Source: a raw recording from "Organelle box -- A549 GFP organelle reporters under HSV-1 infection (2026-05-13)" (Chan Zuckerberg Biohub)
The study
Live human lung adenocarcinoma cells (A549), each well carrying one GFP-tagged organelle marker, were left uninfected or infected with mCherry-tagged herpes simplex virus 1 at MOI 3 and imaged on a spinning-disk confocal.

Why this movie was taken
It is one of 9 uninfected control fields (well A4) for the VPS35 marker, to be compared with 15 infected fields (well B4); fields of one well may overlap and are not independent replicates. It was not chosen for what it shows and may be uneventful. Four panels show one field: top left, GFP-tagged VPS35 (retromer / endosomes), a maximum projection that may not span the cells' whole depth; top right, label-free phase, one plane; bottom left, the virus's mCherry channel, one plane (no virus was added here); bottom right, Hoechst (DNA), one plane. There are 8 frames, at 0, 3, 6, 9, 12, 15, 18 and 21 h after virus was added to the infected wells; cells can move, divide or detach unseen between frames. Scale 0.352 µm per pixel. Fluorescence is shown with gamma 0.7 and fixed contrast, and the brightest parts can saturate. Bleaching, drift and focus are not corrected.

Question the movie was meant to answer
Without infection, how do the VPS35 signal, the cells and their nuclei look over 21 h, and does any of it change?

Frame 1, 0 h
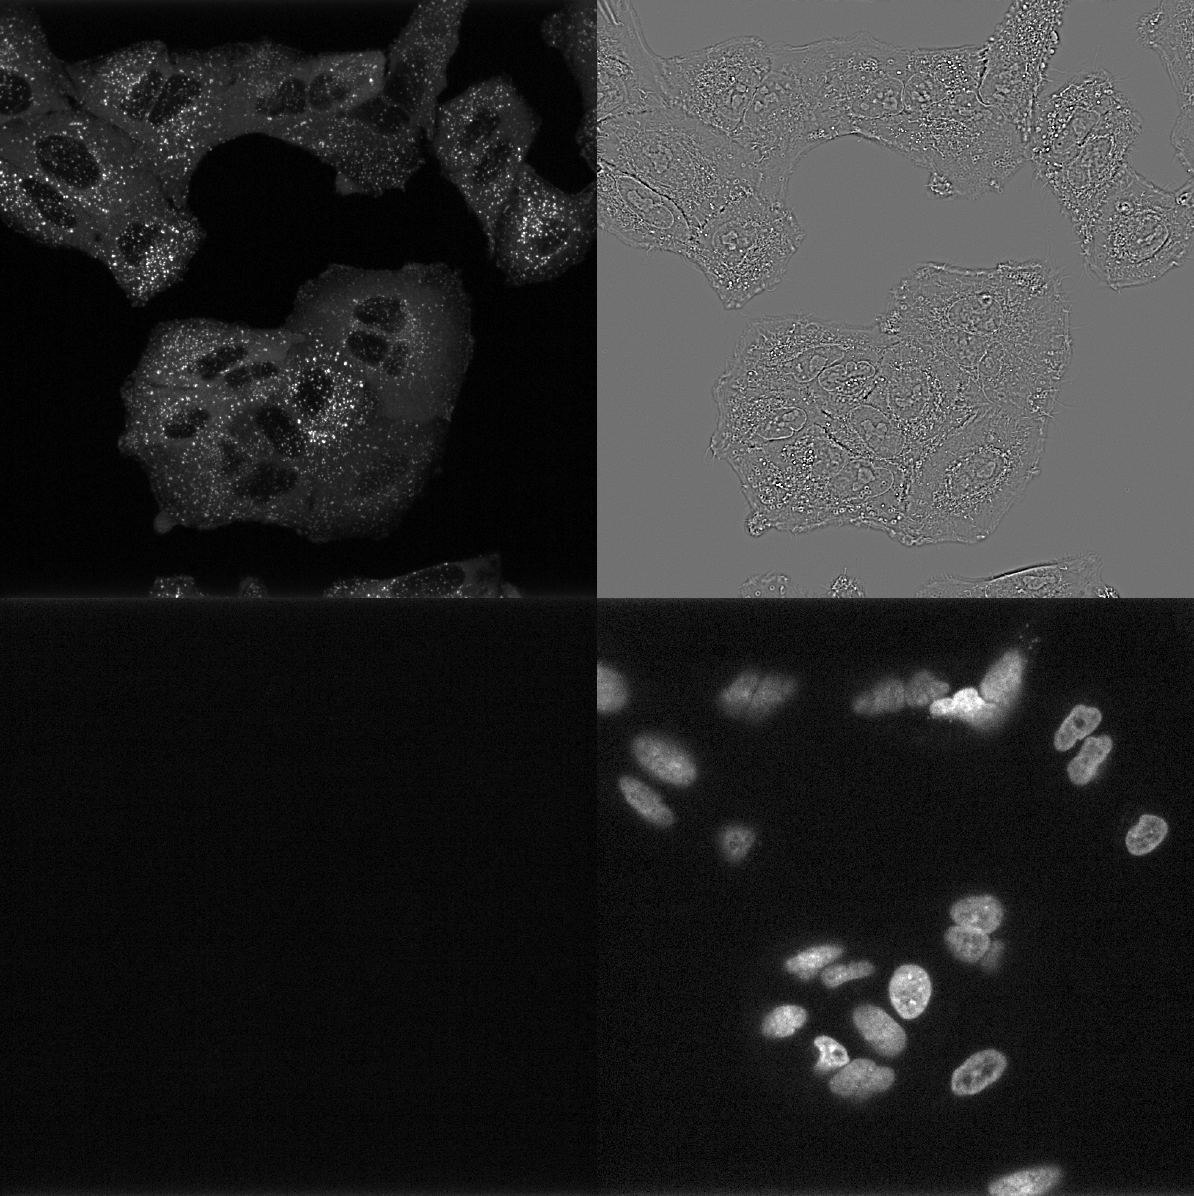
These A549 cells are epithelial lung cancer cells growing as spread islands with bare substrate between them, and each continually sorts membrane cargo through endosomes. VPS35 is the core subunit of retromer, which assembles with VPS26 and VPS29 on endosomes and sends selected receptors back to the Golgi or plasma membrane instead of to lysosomes. Retromer cycles between cytosol and membrane, and both pools are visible: VPS35 forms many discrete puncta, most likely endosomes, over a diffuse cytoplasmic haze, and is largely excluded from nuclei. The balance varies between cells. One cell inside the lower island has large, bright puncta crowded around its nucleus, while neighbours at that island's edge have sparse, fine ones, probably reflecting differences in expression or endosomal load.

The cells are flat, with intact borders. Most nuclei are smooth ovals with dark nucleolar areas, and none shows condensed mitotic chromosomes. Several lie in close pairs, perhaps recent daughters or binucleate cells. A small, indented nucleus in the lower island and a bright, lobed one in the upper sheet stand out, but one frame cannot show whether they are dying. The viral mCherry channel is dark, as expected without virus. This well tests how much endosomes, cells and nuclei change over 21 h on their own, the baseline for judging HSV-1 effects.

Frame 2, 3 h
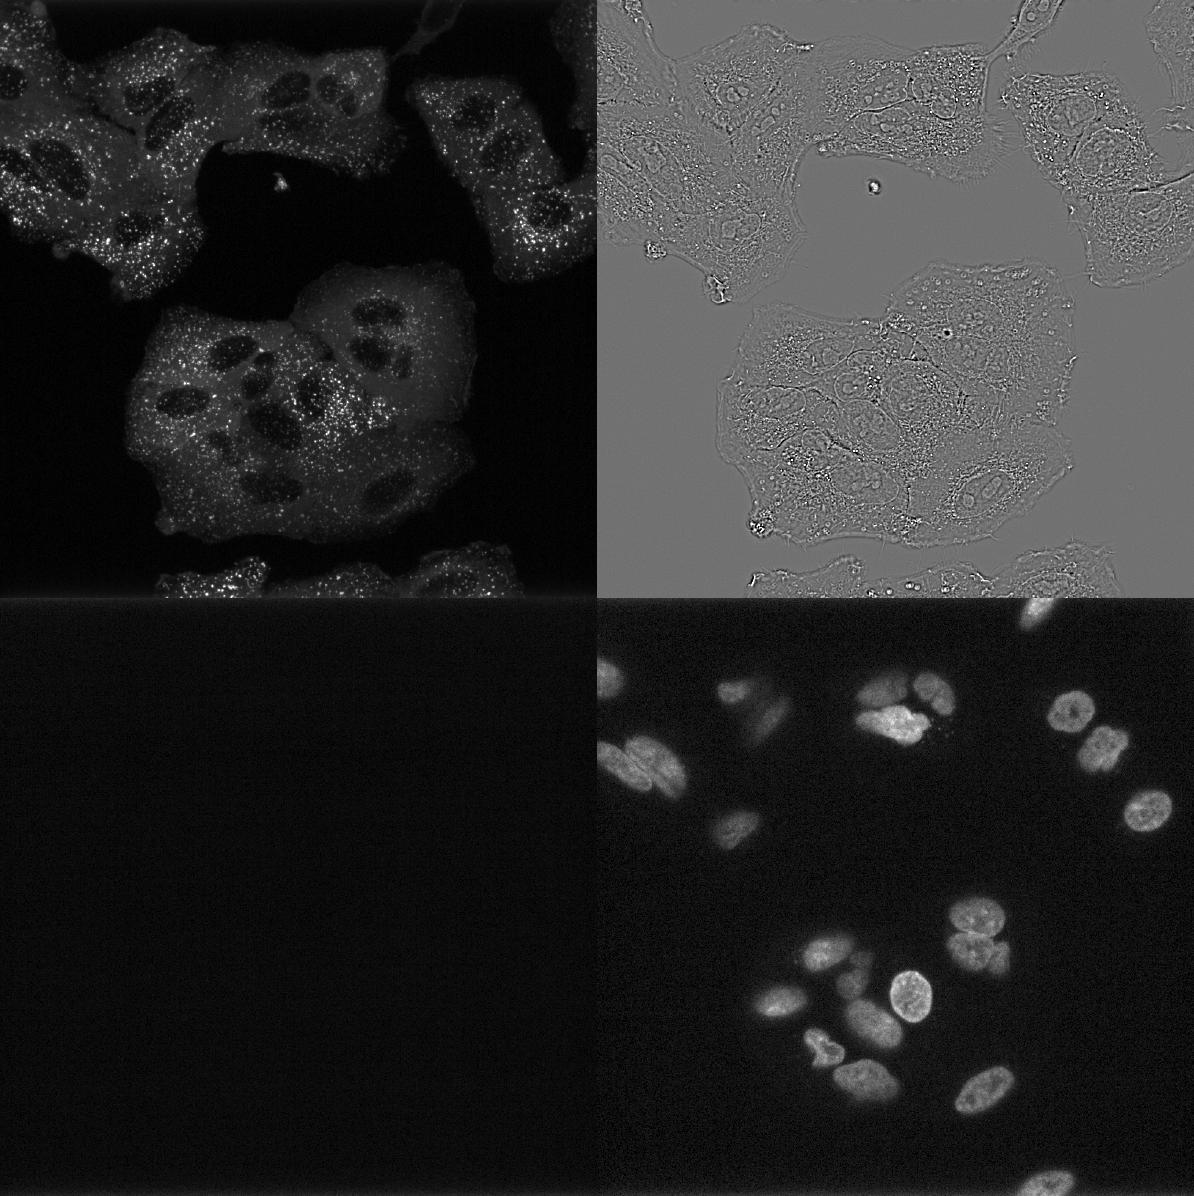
The cells are remodelling their islands by migration while their endosomal system stays much the same. The elongated cell that linked the upper sheet to the right-hand group has pulled away, so the two are now separated by bare substrate. Its nucleus has moved at least 26 µm, to the field border, and a thin trailing process still reaches back to the upper sheet. Such a tail usually means the cell body advances before its rear adhesions release. The nuclei in the neighbouring pair at the right have changed shape and orientation, probably as their cells shift and respread.

VPS35 stays punctate over a cytoplasmic haze. In the brightest cell of the lower island, the puncta keep their size and number but lie more to one side of the nucleus, with their average position about 6 µm from its centre against under 3 µm before. This is consistent with endosomes moving along microtubules.

The bright, lobed nucleus has shifted within an intact cell, and the indented one persists, so neither shows progressing apoptosis. A small VPS35-positive body now lies on bare substrate, probably a shed cell fragment. No mitosis is visible.

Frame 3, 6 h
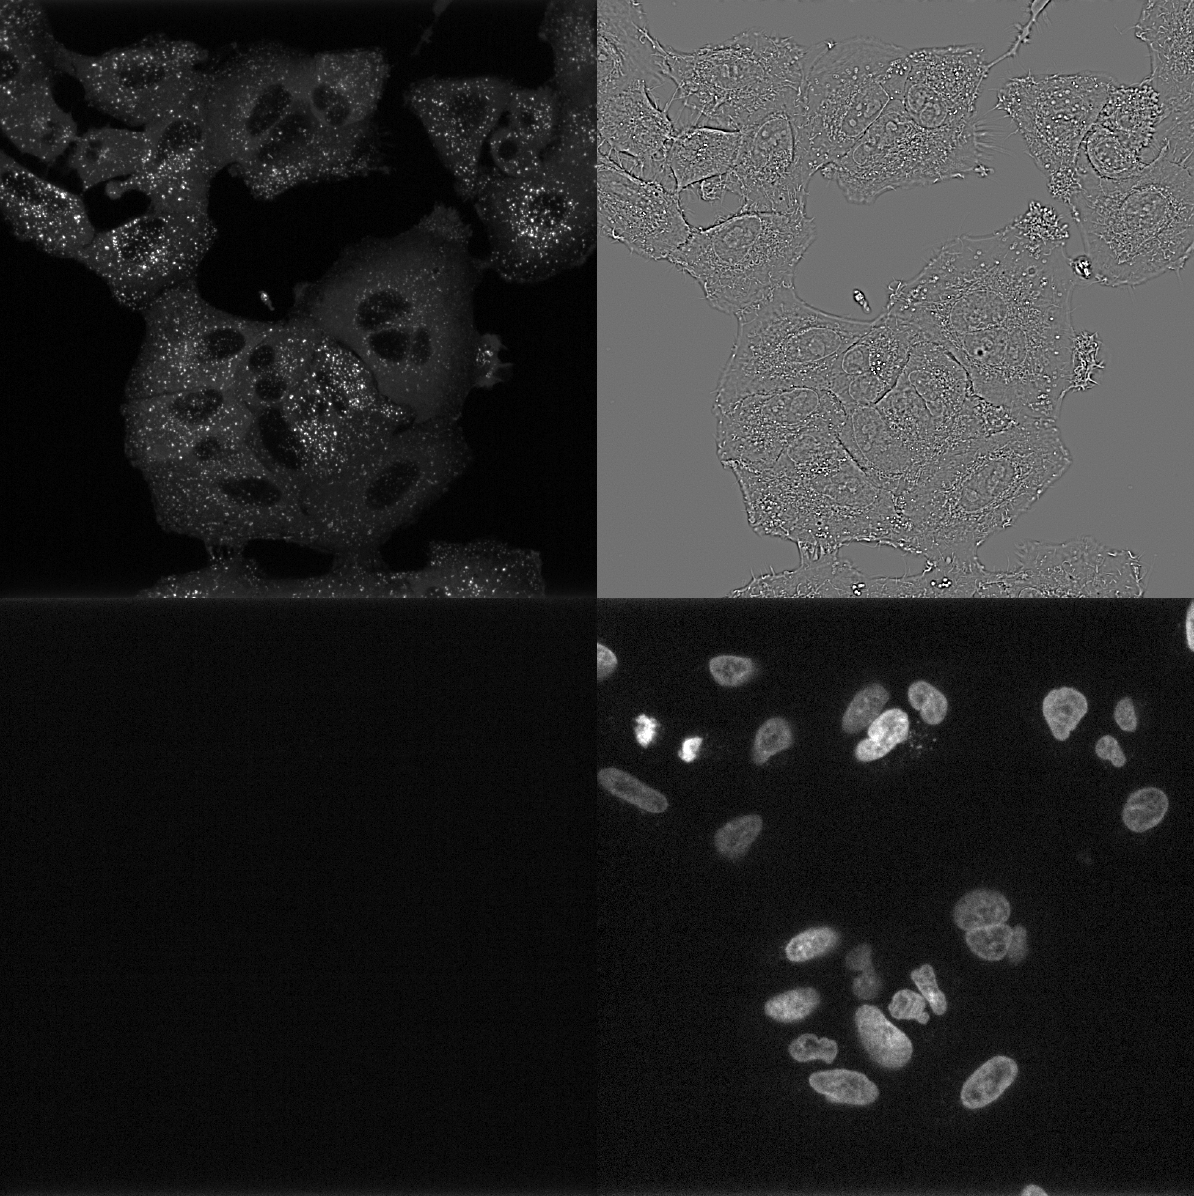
The cells are proliferating and joining their islands together. In the upper sheet, one nucleus of a close pair has given way to two small, dense chromatin masses about 17 µm apart, in two cell bodies joined by a narrow neck. This fits late anaphase or telophase with cytokinesis under way, and the separation and pairing argue against apoptotic fragments. Two other cells probably divided and re-formed nuclei between frames. In the brightest VPS35 cell of the lower island, a large round nucleus is replaced by two small, irregular ones. The right-hand group likewise has two small nuclei where a lobed one lay. Puncta surround the new pair in the lower island, suggesting that both daughters inherited endosomes.

The upper sheet has spread down to touch the lower island, which is now also linked to the cells below and, by a thin bridge from its large multinucleate cell, to the right-hand group. A gap has opened beside the dividing cell. A ragged, VPS35-positive fringe on the multinucleate cell's outer edge is joined to its thin margin, so it is most likely a ruffling or retracting protrusion.

VPS35 otherwise remains punctate, and mCherry stays dark. Division and migration therefore reshape nuclei and redistribute puncta without virus.

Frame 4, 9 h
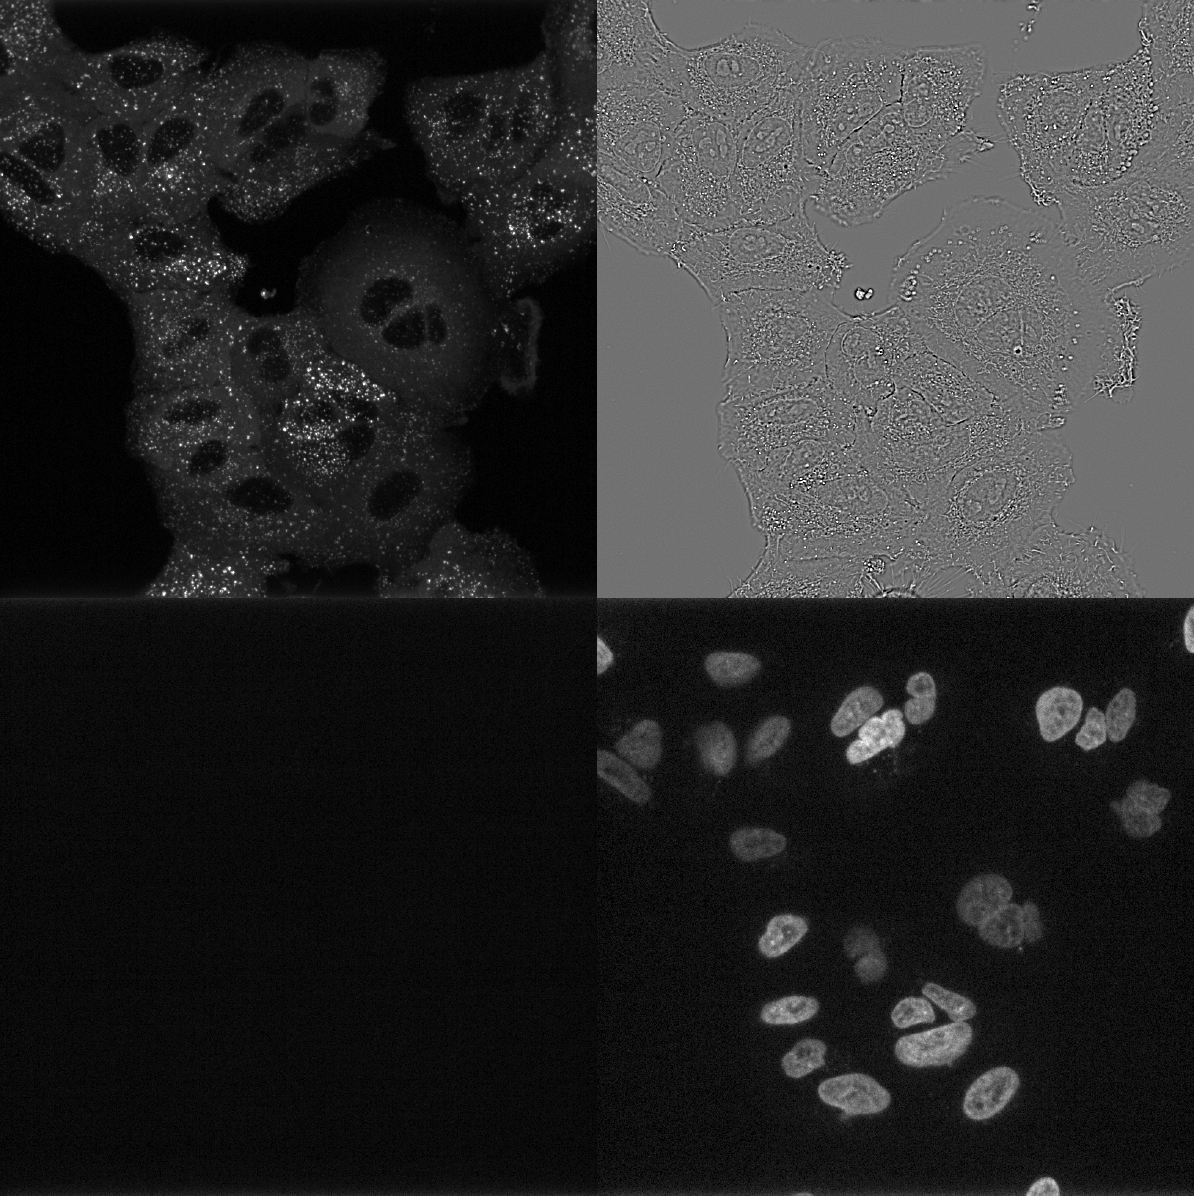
The upper-sheet division has finished. The two dense chromatin masses are now two smooth, dimmer interphase nuclei about 27 µm apart, so the chromatin has decondensed and the nuclei have re-formed. Both daughters have flattened, carry VPS35 puncta and fill the gap that lay beside the dividing cell. The likely daughter nuclei in the lower island and right-hand group have also become fuller and mostly smoother, supporting the divisions inferred at 6 h.

Not every nucleus is becoming more regular. In the right-hand group, a smooth oval nucleus has become a faint, multilobed cluster in a flat cell, perhaps after an unseen faulty mitosis, although deep folding, overlap or focus could contribute.

The large cell of the lower island, which appears to hold three nuclei, has withdrawn its upper protrusion and spread a broad, rounded lamella, with VPS35 still mostly diffuse. The ragged fringe on its outer edge now forms a ruffled rim around a thin sheet of cytoplasm that contains a few puncta and runs back into the cell. That favours an advancing, ruffling margin over a detached fragment. In one upper-sheet cell, puncta now cluster between nucleus and free edge, probably through endosome transport. mCherry remains dark.

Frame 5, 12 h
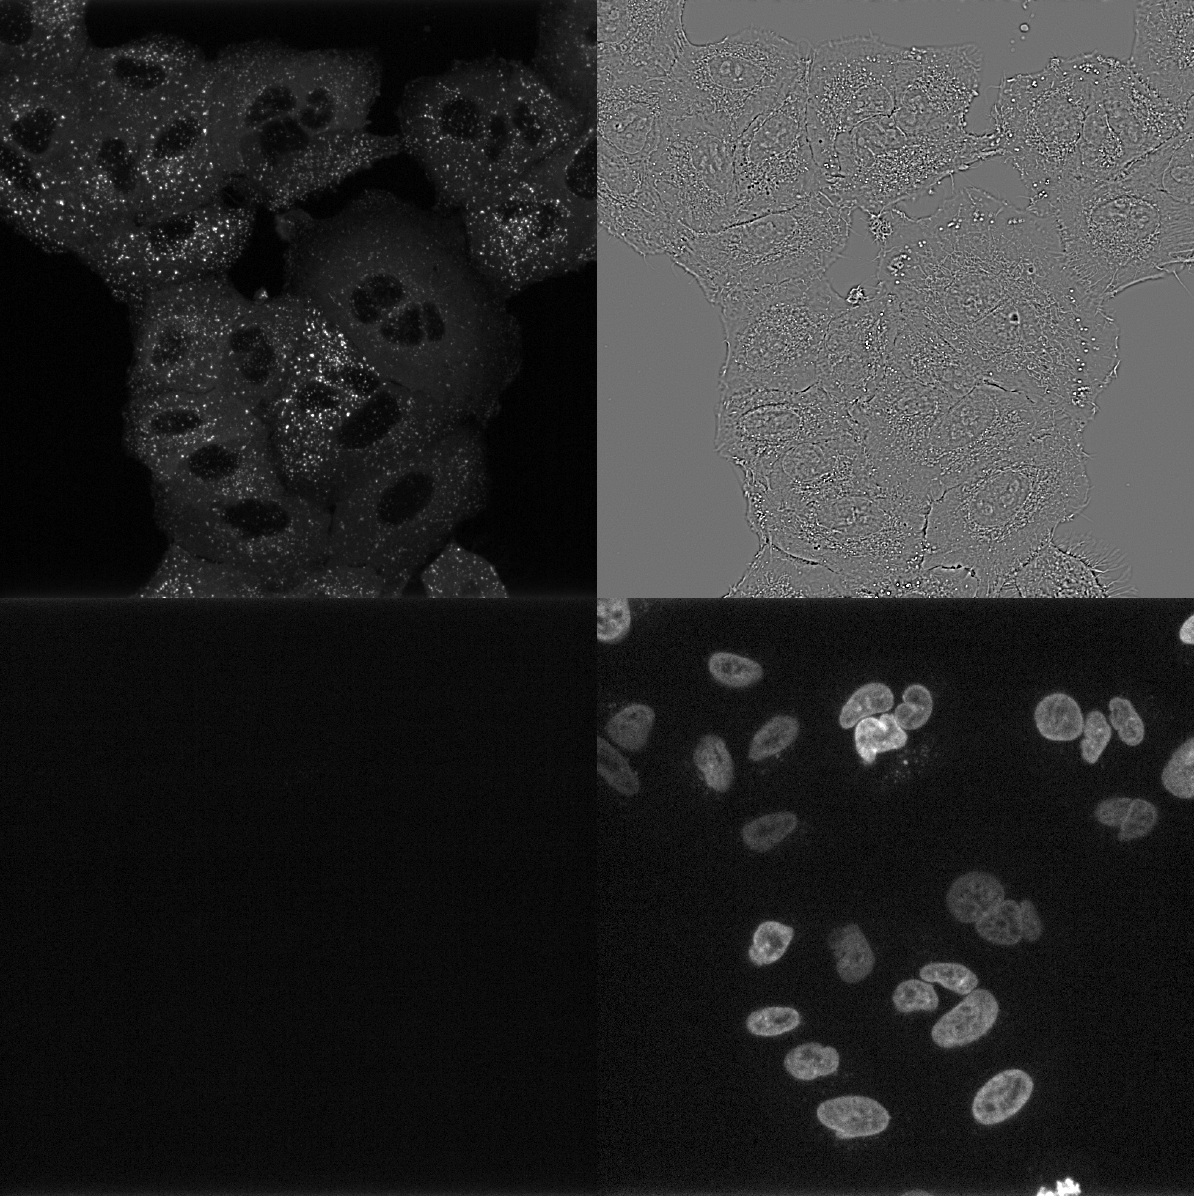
The islands are knitting into one sheet while another cell apparently enters mitosis. The middle of the upper sheet has regained contact with the right-hand group through a pointed protrusion, and the large multinucleate cell has spread up to the upper sheet, narrowing the gap between them. Its lamella now covers the ground inside its former ruffled outer rim, and the ruffle has subsided.

In the cell cut off by the lower border, a smooth nucleus has become a very bright, irregular chromatin mass. The cell has narrowed and left fine retraction fibres, so early mitosis is likelier than apoptosis.

The multilobed nucleus in the right-hand group now appears as two smooth, abutting lobes or nuclei, weakening the case for lasting fragmentation. The bright upper-sheet nucleus is more tightly folded, with Hoechst specks still nearby, perhaps extranuclear DNA or dye in vesicles, though its cell remains attached.

VPS35 puncta persist, more dispersed in the brightest cell and in the upper-sheet cell where they had clustered. mCherry remains dark.

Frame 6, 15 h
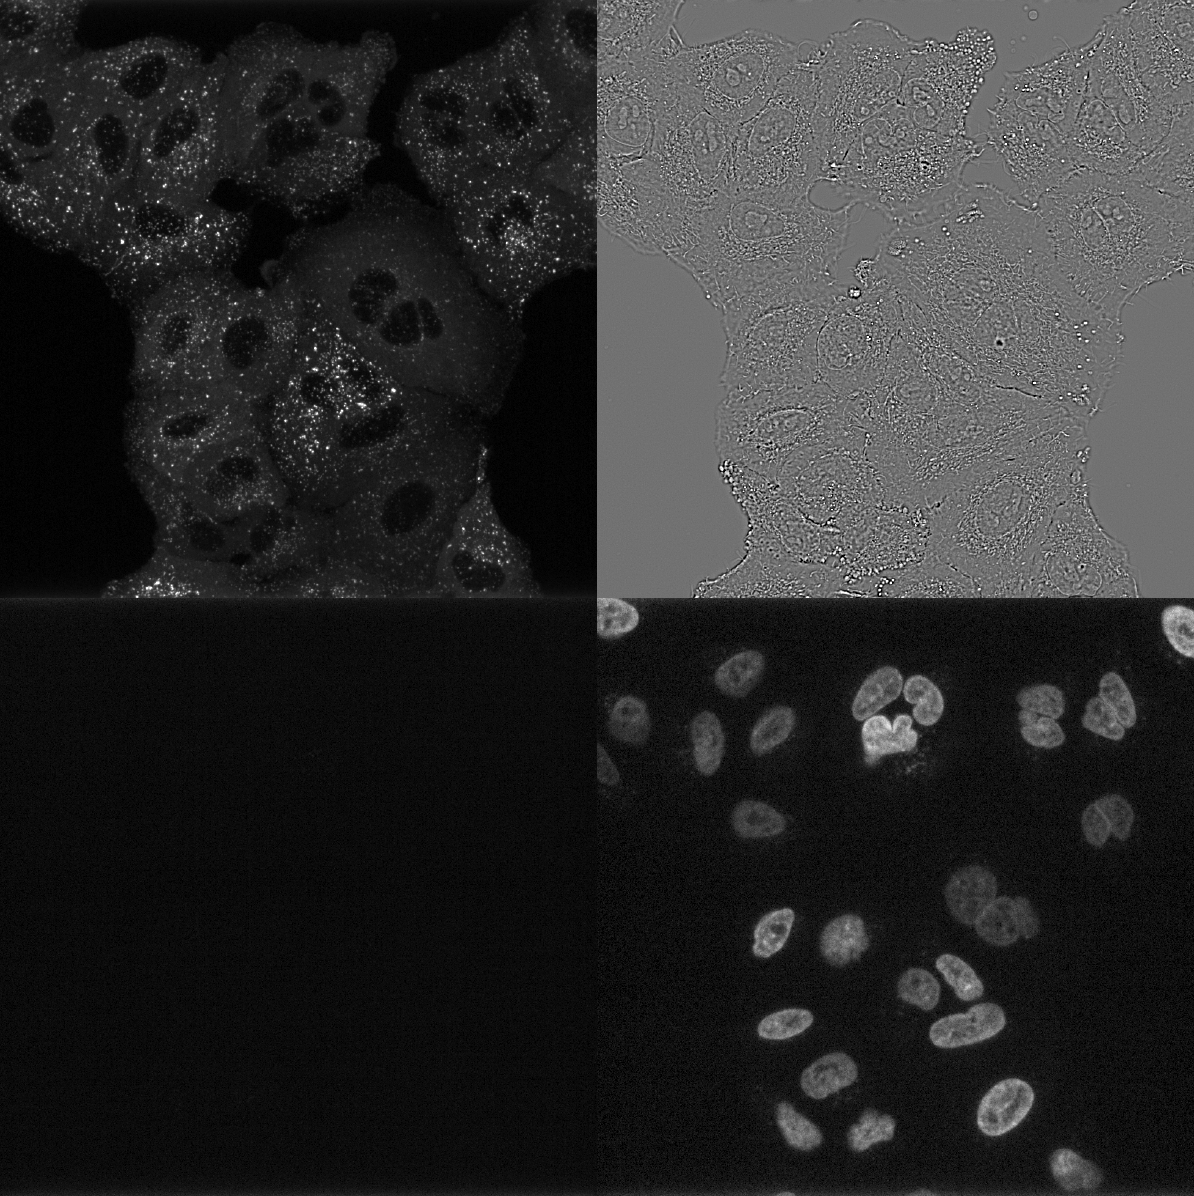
The islands keep dividing and rearranging their contacts. In the lower island, one large oval nucleus is replaced by two small, slightly irregular nuclei about 26 µm apart, so that cell has probably divided between frames. The cell at the lower border now has a dimmer interphase-like nucleus and has spread up the island's edge, which supports mitosis over apoptosis at 12 h; its sister is not identifiable.

In the right-hand group, a round nucleus has become two abutting lobes, either newly re-formed daughters or one folded nucleus. A lower-island nucleus that was deeply constricted in earlier frames has become rounder, with grainier Hoechst, perhaps early prophase or a focus change.

The middle of the upper sheet has pulled back, thinning its bridge to the right-hand group and opening a gap on its other side. Round, bleb-like bodies at its free edge probably reflect local contraction, since its nuclei have not collapsed. The large multinucleate cell now meets the upper sheet along a thin lamella. VPS35 remains punctate, including in the new daughters, and mCherry stays dark.

